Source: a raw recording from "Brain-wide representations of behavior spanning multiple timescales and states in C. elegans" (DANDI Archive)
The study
The authors image calcium across the head neurons of freely crawling adult C. elegans while measuring locomotion and feeding, and ask how neurons represent behaviour, over which timescales, and how this depends on the animal's state.

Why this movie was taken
It is one baseline animal of a 38-worm collection (young adult, NeuroPAL strain SWF702); no stimulus was given. A stage tracks the head under a spinning-disk confocal. Spots are neuronal nuclei, not identified here. Left: GCaMP (brighter with calcium) as recorded, turning with the head. Top right: the same, centred and rotated. Bottom right: calcium-insensitive red nuclear markers, aligned alike; changes shared by both right panels are motion or focus. The clip is 100 volumes of 1600, about 0.6 s apart, 0 to 59.53 s; 0.36 µm per pixel. Maximum projection over depth, so nuclei can overlap; lightly smoothed; fixed contrast per channel; rigid alignment only; no bleaching correction. Fast movement smears nuclei; the view may be rotated or mirrored. Behaviour, from a separate camera: reversals (backward crawling) at 14.4-24.7 s and 45.1-57.7 s; pumping about 1.0-2.4 per s (6 s means).

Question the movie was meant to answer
Does GCaMP brightness in any head nuclei change over the minute, independently of the red channel, and is any change related in time to crawling direction or feeding?

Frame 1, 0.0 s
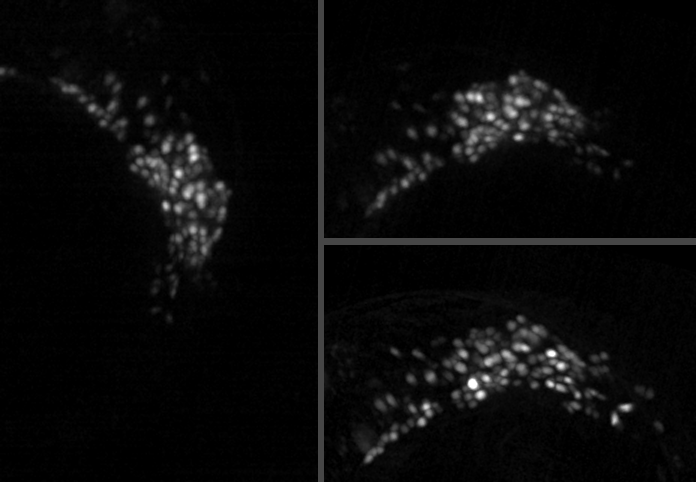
The worm's head ganglia form its main brain: well over a hundred neurons packed around the pharynx, wired together mostly in the nerve ring. Sensory neurons and interneurons here feed command and motor neurons that set crawling direction and head bending, while the pharynx has its own small nervous system for pumping. When a neuron depolarises, calcium enters and spreads to the nucleus, where GCaMP brightens over roughly a second, so each spot reports slow activity rather than single electrical events. In other work, neurons such as AVA and AVE rise during reversals and others, such as AVB and RIB, during forward runs; none is identified here. The recording asks whether such signals appear as this unstimulated animal changes direction and feeds.

At the start the animal is not reversing; the first reversal comes at 14.4 s. Its head is held in a deep bend, with the dense ganglia at the curve, a few sparse nuclei probably toward the nose, and a single file on the inner side that is probably the retrovesicular ganglion and anterior ventral cord, which would make this a ventral bend. Many nuclei carry moderate GCaMP signal and some are brighter, and the brightest red nuclei are not the brightest in GCaMP. Reporter expression differs between cells, so one frame cannot say which neurons are active.

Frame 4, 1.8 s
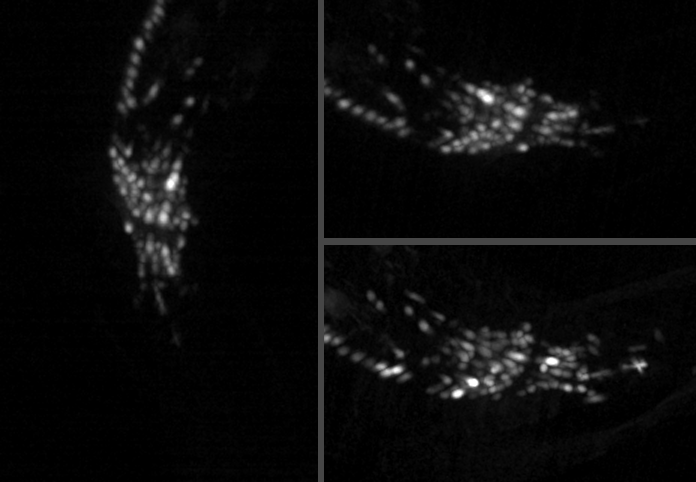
The worm swings its head from the first bend, through straight at about 1.2 s, into a shallower opposite bend by 1.8 s, a rapid half-cycle of head undulation outside any reversal. As the neck straightens, the single file of nuclei separates clearly, which strengthens its reading as ventral cord. It now lies on the outer curve, so this bend is probably dorsal. In other work, head motor neurons such as SMD and RMD drive such swings by contracting dorsal and ventral muscles alternately. A nucleus-poor gap, clear in both channels, probably marks the nerve ring, with the anterior ganglion on its nose side.

Behind that gap, on the side away from the cord, a neighbouring pair of nuclei looks brighter in GCaMP by 1.2 s without a matching red increase. By 1.8 s the two have merged, so overlap adds to their brightness. A calcium rise accompanying the bend is possible, but one swing cannot establish it. Most other nuclei show no clear calcium change.

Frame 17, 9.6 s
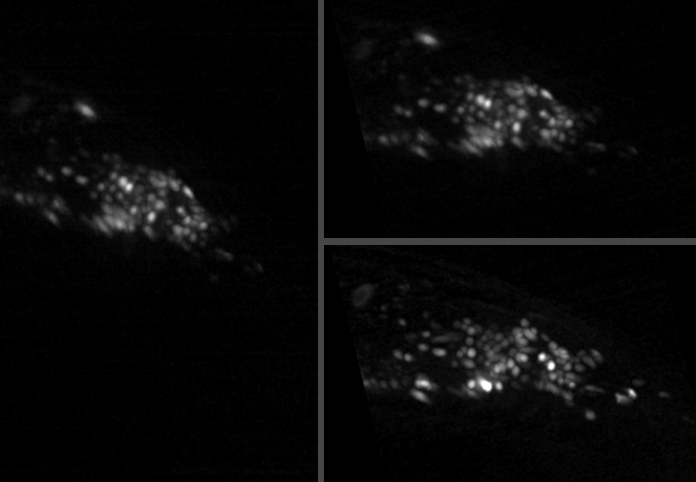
Outside any reversal, the worm carries its head through the next half-cycle of undulation, more slowly than the first. The dorsal bend relaxes and the neck is nearly straight by about 6 s. By 8.4 s the nose turns toward the cord side, so the bend is becoming ventral. Nuclei there crowd and blur together, so their merged GCaMP signal is not evidence of a calcium rise.

The bright pair behind the nerve ring stays bright while the head straightens and is only modestly dimmer by 8.4 s. That weakens the earlier idea of a brief rise tied to the dorsal swing. A nucleus on the dorsal edge near the nerve ring roughly doubles in GCaMP between 6.0 and 8.4 s, then dims again by 9.6 s. Its faint red signal rises and falls by about the same factor, so the bend probably brought this cell into better view and no calcium rise need be involved.

An isolated dorsal cell behind the ganglia also appears in GCaMP by 8.4 s, with no clear red counterpart. A large neighbouring body fades in GCaMP, and less in red, as tissue shifts in depth, so this cell may simply have come into view.

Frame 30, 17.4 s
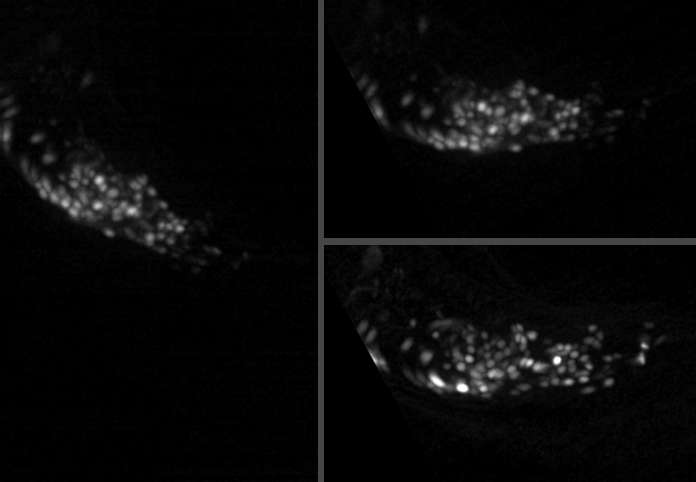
The worm switches from outside a reversal to crawling backward at 14.4 s. Before that its head flicks quickly, straightening and then turning ventrally again by 13.2 s. After reversal onset the head is straighter, and by 17.4 s the neck behind it curves dorsally, with the ventral cord on the outside.

The bright pair behind the nerve ring is the best candidate so far for a direction-related signal. It stays bright through the head swings and is only slightly dimmer just after onset (15.0 s), then dims clearly by 16.2 s and no longer stands out as a pair at 17.4 s. Most of the fall is in the noseward member, which loses about half its GCaMP signal between 14.4 and 17.4 s while its red signal changes little; the other loses about a fifth. A falling calcium level after forward drive is withdrawn would fit, as in AVB or RIB elsewhere (PMC8570696), but this is one transition in unidentified cells.

The isolated dorsal cell is faint from 15.0 s, but without a red reference that could be movement. No nucleus shows a convincing reversal-linked rise yet.

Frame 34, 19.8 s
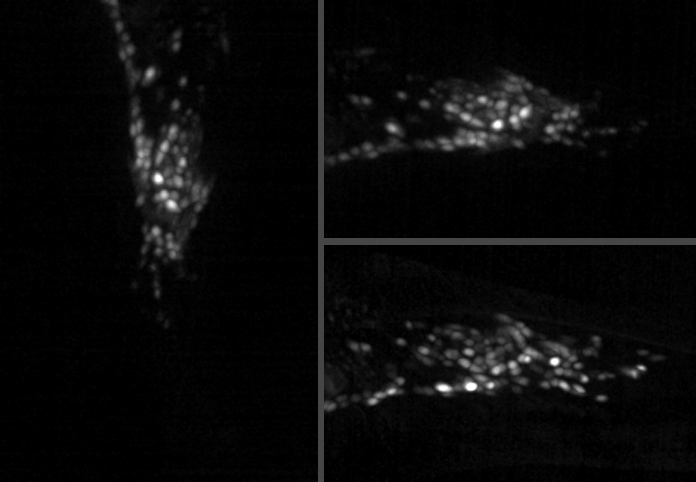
Midway through the reversal, one neuron now gives the first plausible reversal-linked calcium rise. Its nucleus lies just behind the nerve ring, toward the cord side but apart from the cord file. It was moderate in GCaMP at 17.4 s, stands out by 18.0 s, and remains among the brightest nuclei through 19.8 s. Nearby red nuclei show no matching rise, and the signal persists while posture changes, so a single chance overlap is less likely. The rise becomes obvious over 3 s after backward crawling began, so the cell may be tracking the ongoing reversal rather than starting it. Reversal neurons such as AVA or AVE are possibilities, but a head-bend signal is not excluded. A neighbour nearer the ring also looks brighter by 19.8 s, less securely.

Meanwhile the dorsal neck bend relaxes until the cord is nearly straight, as the body wave continues during backward crawling. A cell behind the ganglia, near the cord, is bright in GCaMP from 18.6 s without a clear red counterpart, so it may only have shifted into view.

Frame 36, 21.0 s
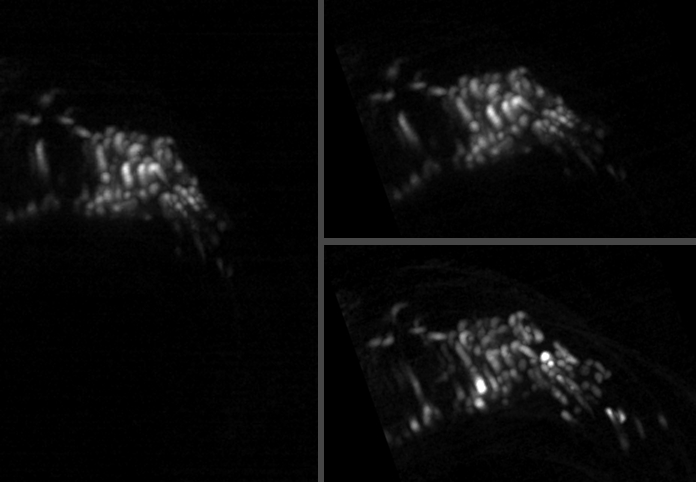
The worm bends sharply toward its cord side within about 1.2 s, still crawling backward, so the bend is probably ventral. At 20.4 s the strongest curve lies in the neck behind the ganglia; by 21.0 s it lies near the nerve ring, with the nose turned ventrally. A bend moving headward fits the tail-to-head wave of a reversal, as motor neurons and muscle draw the head back around the curve. In other work, deep ventral bends often follow reversals, but this one occurs while backward crawling continues.

The candidate reversal neuron and its neighbour nearer the ring remain among the brightest GCaMP nuclei, supporting a signal that outlasts one posture. Both look less intense, but fast movement smears nuclei in both channels, so this is not evidence of falling calcium. The isolated bright cell near the cord now seems to have a faint red counterpart, correcting the earlier impression that it lacked one; a calcium rise there remains unproven.

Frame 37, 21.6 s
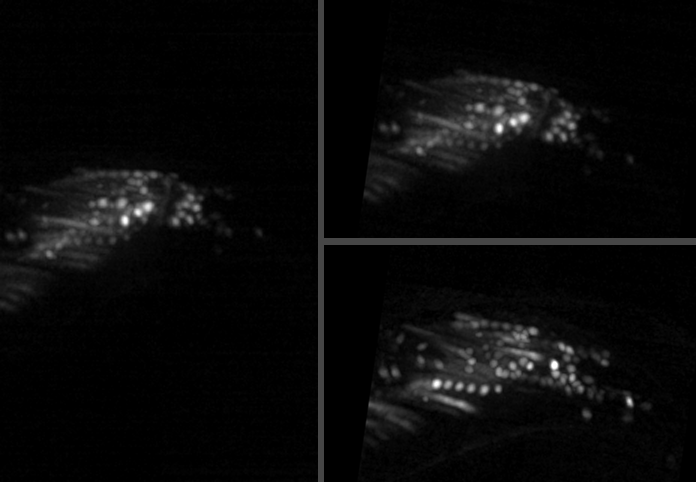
The worm is still crawling backward and relaxes the sharp nose turn of 21.0 s into a shallower arch, still curved toward the cord side. The change is fast: nuclei near the nerve ring are round, whereas many in the neck are drawn into streaks in both channels, so part of the volume was captured during movement. Those streaks say nothing about calcium. The evenly spaced red row on the cord side is probably also motion: one strongly red nucleus caught at successive depths, not a file of separate cord neurons.

The sharper view resolves three bright GCaMP nuclei just behind the nerve ring: the candidate reversal neuron and two neighbours toward the ring. All three were visible, though smeared, at 21.0 s. Their red counterparts are only moderate and no brighter than before, so focus shared by both channels does not explain their prominence. Their persistence supports sustained calcium during the reversal, possibly in a co-active group, but the crisper spots exaggerate any increase since 21.0 s. Whether they fall after 24.7 s is the useful test.

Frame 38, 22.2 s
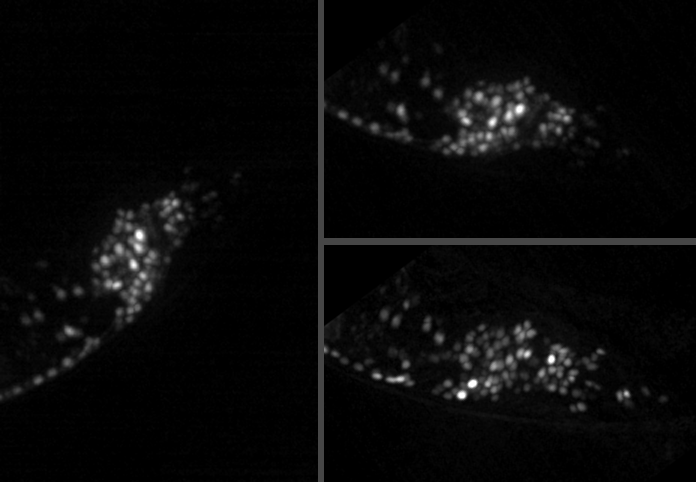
The worm, still crawling backward, reverses the curvature of its neck within about 0.6 s. The ventral cord now lies on the outer curve, so the probable ventral bend has given way to a dorsal one. Motor neurons in head and cord probably switch contraction from ventral to dorsal muscle here. Nuclei are mostly crisp, so movement has slowed.

The three bright neurons behind the nerve ring persist through this switch, with matching order and spacing and no exceptional red signal. That favours sustained reversal-related calcium over a signal tied to ventral bending. The neuron nearest the ring is now the brightest, while the original candidate is slightly dimmer; overlap could explain this small change. Many other nuclei look clearer only because smearing has ended.

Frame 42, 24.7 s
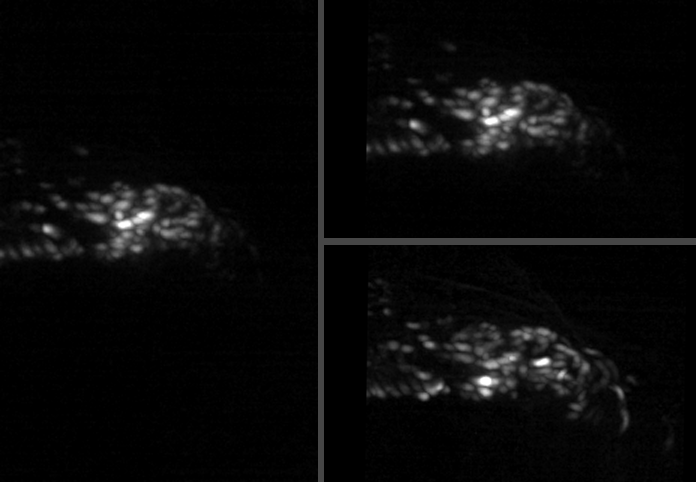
The worm finishes its reversal by unwinding the dorsal neck bend and then swinging its nose sharply toward the cord side, probably ventrally. The neck straightens gradually until 24.1 s. Within the next 0.6 s the nose hooks over, and nuclei are drawn into streaks in both channels, most strongly toward the nose. The timing fits the ventral turn that often follows a reversal in other work, where neurons such as SMDV and RIV help drive it. Whether this deepens into a full reorienting turn is not yet clear.

The three bright neurons behind the nerve ring stay bright through straightening to 24.1 s, without matching red. The original candidate regains prominence by 22.8 s, so its dimming at 22.2 s was probably overlap or focus. Their calcium has therefore not clearly fallen before the reversal ends; at 24.7 s they smear together, so that frame cannot time a decline. Two nuclei farther back also look brighter at 22.8–23.5 s, but less securely.

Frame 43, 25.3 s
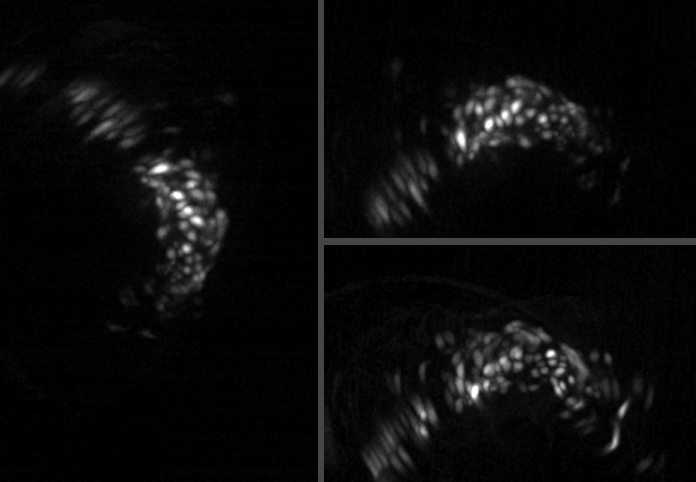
The worm deepens the nose swing at the end of its reversal into a strong turn toward the cord side, probably ventral. Within 0.6 s its head axis rotates by well over half a right angle, and the ganglia now lie along an arch. This supports a post-reversal reorienting turn, with ventral head and neck muscles probably contracting together as SMDV and RIV drive them in other work. The neck is still moving fast: its nuclei are stripes in both channels, while those near the nerve ring are crisp.

The three bright neurons behind the nerve ring are resolved again, in a similar row and with only moderate red. Their calcium has not clearly fallen just after reversal ended, but nuclear GCaMP decays over seconds, so this is too early to test the link. A nucleus farther back, at the rear of the ganglia, is now also very bright; its clear, smeared red counterpart and uncertain identity make a calcium rise unproven.

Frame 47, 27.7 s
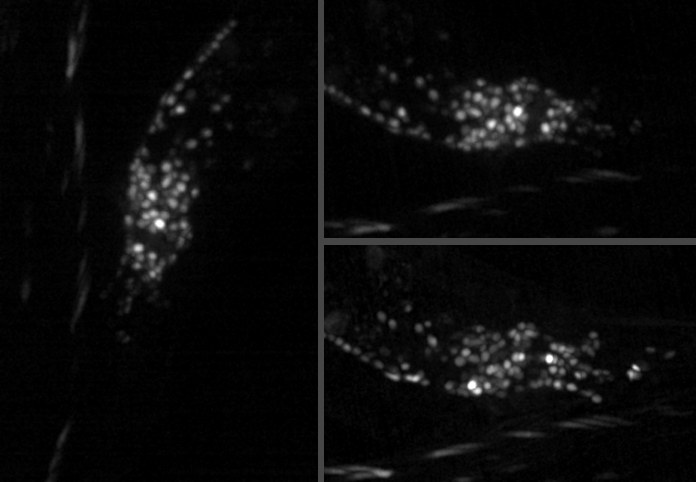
The worm brings its head around the ventral turn until the ganglia lie beside its own body, completing what looks like an omega turn. The arch through the ganglia opens by 26.5 s while the neck behind remains curled. From 27.1 s a string of elongated nuclei, present in both channels, runs along the head's cord side. It is probably the worm's more posterior ventral cord, stretched into streaks as body and head slide past each other, consistent with forward crawling; in other work the head slides along the ventral side of the body as an omega turn closes (PMC3614513). Ventral cord facing the head's cord side supports the earlier dorsal-ventral assignment.

The trio behind the nerve ring has not clearly shut off about 3 s after the reversal. The middle cell loses prominence by 27.1 s and the original candidate is slightly dimmer by 27.7 s, but the original's red falls with it; the one nearest the ring stays brightest. The rear nucleus, crisp and bright at 25.9 s, dims by about a third by 27.1 s. Its red falls by a similar fraction, so a calcium decline there is unproven. One nucleus just noseward of the ring rises by about a third between 25.3 and 26.5 s without a lasting red increase, then returns to its starting level by 27.7 s: the best candidate for a brief signal tied to the turn itself.

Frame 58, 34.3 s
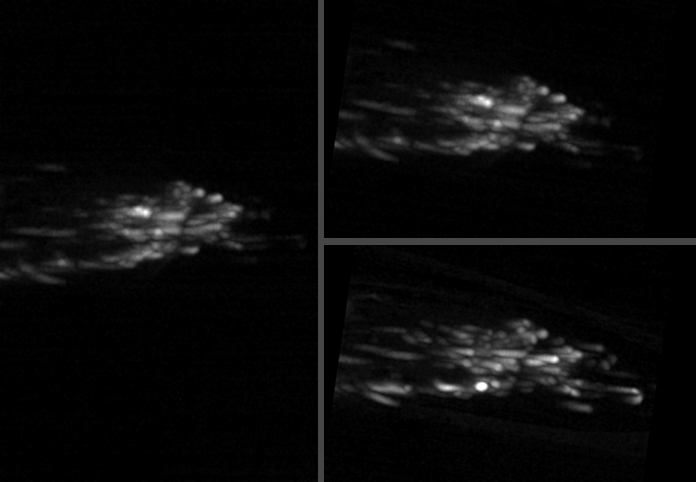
The worm leaves its omega turn and moves off outside any reversal. The head slides clear of its body by about 30 s, with the ventral cord on the outer side of a dorsal neck bend, which then opens until head and neck are nearly straight at 34.3 s. Nuclei then streak along the head axis in both channels, consistent with a fast forward advance, though streaks alone give no direction.

Behind the nerve ring, on the side away from the cord, a close pair of nuclei becomes prominent in GCaMP from about 30 s and stands out through 34.3 s, without matching red. It occupies the region of the early bright pair that dimmed during the reversal. If these are the same cells, their recovery strengthens the forward-related reading, with AVB or RIB only possibilities.

The reversal-linked trio's region still holds bright nuclei at 30–32 s, so the dimming at 27 s was probably partly overlap. The trio is less prominent from 33.1 s, but smearing prevents timing a calcium fall.

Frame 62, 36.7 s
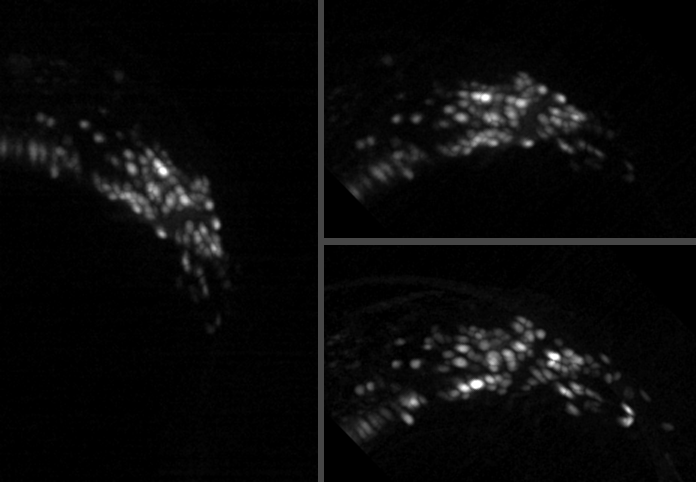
The worm bends its head toward the cord side, probably ventrally, during continued travel outside any reversal. The nose begins to curve by 35.5 s, and the bend deepens until the whole head has swung around by 36.7 s, with the cord on the inner side. This fits another half-cycle of head undulation, probably driven by ventral head and neck muscles contracting as the dorsal ones relax.

The bright pair behind the nerve ring, away from the cord, persists in GCaMP without matching red, both while the head is nearly straight and as it bends. That favours a sustained forward-related state over a signal tied to one bend, though the cells' identity remains unknown. Sharper views from 34.9 s show only moderate signal where the reversal-linked trio stood out. This supports a calcium decline by about 10 s after the reversal, without fixing its onset.

The row of stripes in the neck at 36.1–36.7 s appears in both channels and probably reflects tissue moving during volume capture, not separate active motor neurons.

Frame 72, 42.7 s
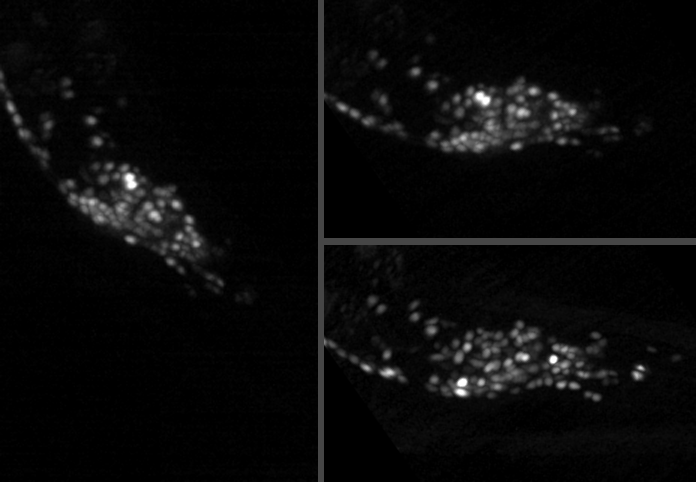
The worm keeps travelling outside any reversal, swinging its head through further undulations. The ventral bend opens by 37.9 s and the neck curves dorsally at 38.5-39.7 s. It then relaxes, with the nose briefly turned ventrally at 40.9 s, before bending dorsally again by 42.7 s. Head motor neurons probably drive this alternation.

The pair behind the nerve ring, away from the cord, stays prominent throughout and becomes the brightest GCaMP feature, with no matching red rise. Persistence through successive bends strengthens a sustained forward-related calcium signal. The pair fluctuates, strongest at 39.1-39.7 and 42.7 s and weakest at 37.9 and 41.5 s. These ups and downs do not follow head curvature consistently: the pair is still strong at 40.9 s, with the nose turned ventrally. Its peaks reach the top of the display range and the two nuclei sometimes overlap, so a bend-related modulation is not established.

The reversal-linked trio's region remains moderate, consistent with low activity before the next reversal at 45.1 s. That transition can test both candidate groups again.

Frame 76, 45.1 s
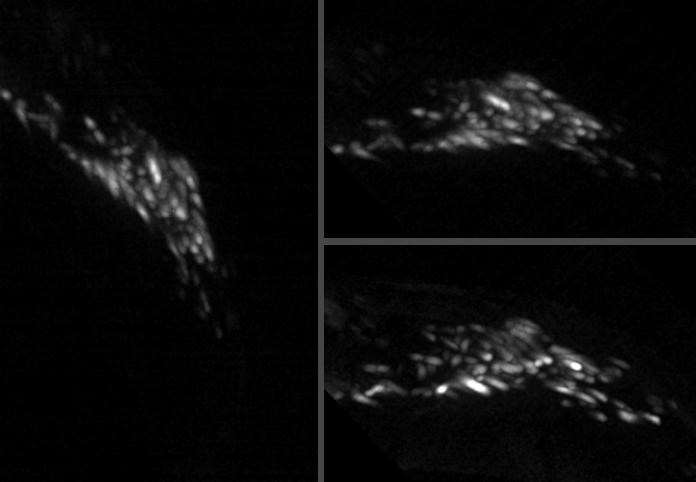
The worm switches into its second reversal at 45.1 s, after opening its dorsal neck bend and swinging its nose toward the cord side, probably ventrally. The neck straightens gradually to 43.9 s. The nose then turns quickly, and by 45.1 s the ganglia form an arch with the cord on the inner side. A ventral head turn also preceded the first reversal, but ordinary undulation produces such turns too, so two cases do not make it a trigger.

The pair behind the nerve ring, away from the cord, stays bright in GCaMP as the dorsal bend relaxes and through 44.5 s, without matching red. Its calcium therefore does not clearly fall before backward crawling starts, as at the first onset. At 45.1 s it is a dimmer, merged streak, but nuclei smear in both channels, so this is not yet a decline. The reversal-linked trio's region shows no clear rise before onset; the next few seconds are the test for both groups.

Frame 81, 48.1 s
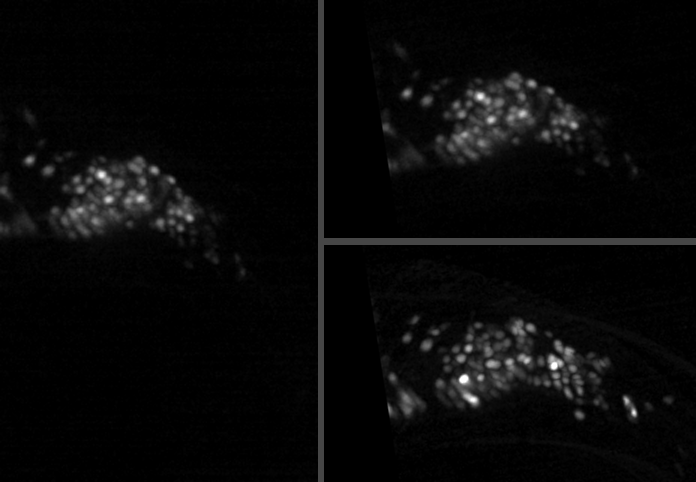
The worm is now crawling backward, and its head first straightens, then bends again toward the cord side, probably ventrally. The nose turn present at onset unwinds by 46.3-46.9 s. From 47.5 s the neck curves, and by 48.1 s the ganglia form an arch with the cord side inside, as in the first reversal at 21.0 s. Nuclei stay mostly round this time, so calcium is easier to compare.

The forward-related pair reappears as two bright nuclei at 45.7 s, so its dimness at 45.1 s was partly smearing. Its two members then part ways. The noseward cell dims stepwise from 45.7 s and has lost about a third of its GCaMP signal by 47.5 s, while its red signal falls less; by 48.1 s it no longer stands out. The other cell stays bright throughout. In the first reversal too, the noseward cell fell most, so a repeated, cell-specific loss of calcium starting within about 2 s of backward crawling is likely, though overlap in the new bend may contribute. In the reversal-linked trio's region, a few nuclei are somewhat bright at 48.1 s, but no convincing rise is resolved. The first rise became obvious over 3 s after onset, so its absence is not yet decisive.

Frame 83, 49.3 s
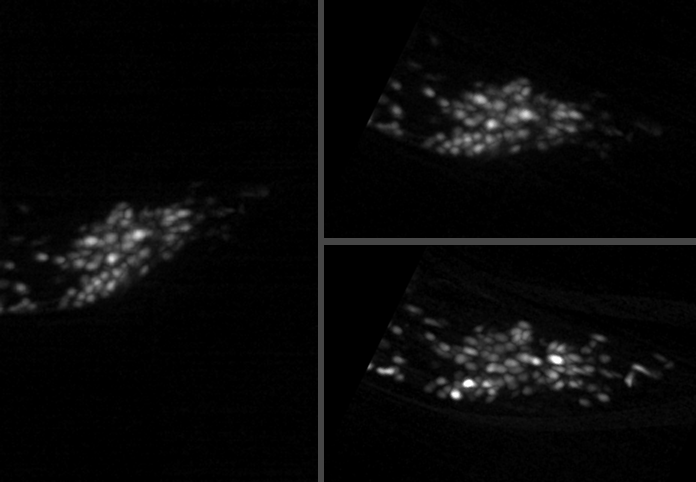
The worm, still crawling backward, unwinds its probable ventral bend and swings its head into a shallow dorsal one within 1.2 s. At 48.7 s the head straightens while neck nuclei streak in both channels; by 49.3 s the cord side lies on the outer curve. The same ventral-to-dorsal switch occurred near 22 s, so it fits the body wave of backward crawling, with motor neurons probably shifting contraction to dorsal muscle.

In the reversal-linked trio's region, two nuclei stay bright through the switch. The one nearer the nerve ring and the likely original candidate reach about the same GCaMP level by 49.3 s, each some 10-20% above 48.1 s, with no rise in red. About 4 s after onset, this may be the start of a repeated reversal-linked rise, but it is still small and the spot nearer the ring looks elongated and could include an overlapping neighbour. The remaining bright nucleus where the forward-related pair stood loses about a quarter of its signal. Its red falls too, and nuclei are slightly smeared, so this is weak evidence for a calcium decline in that cell.

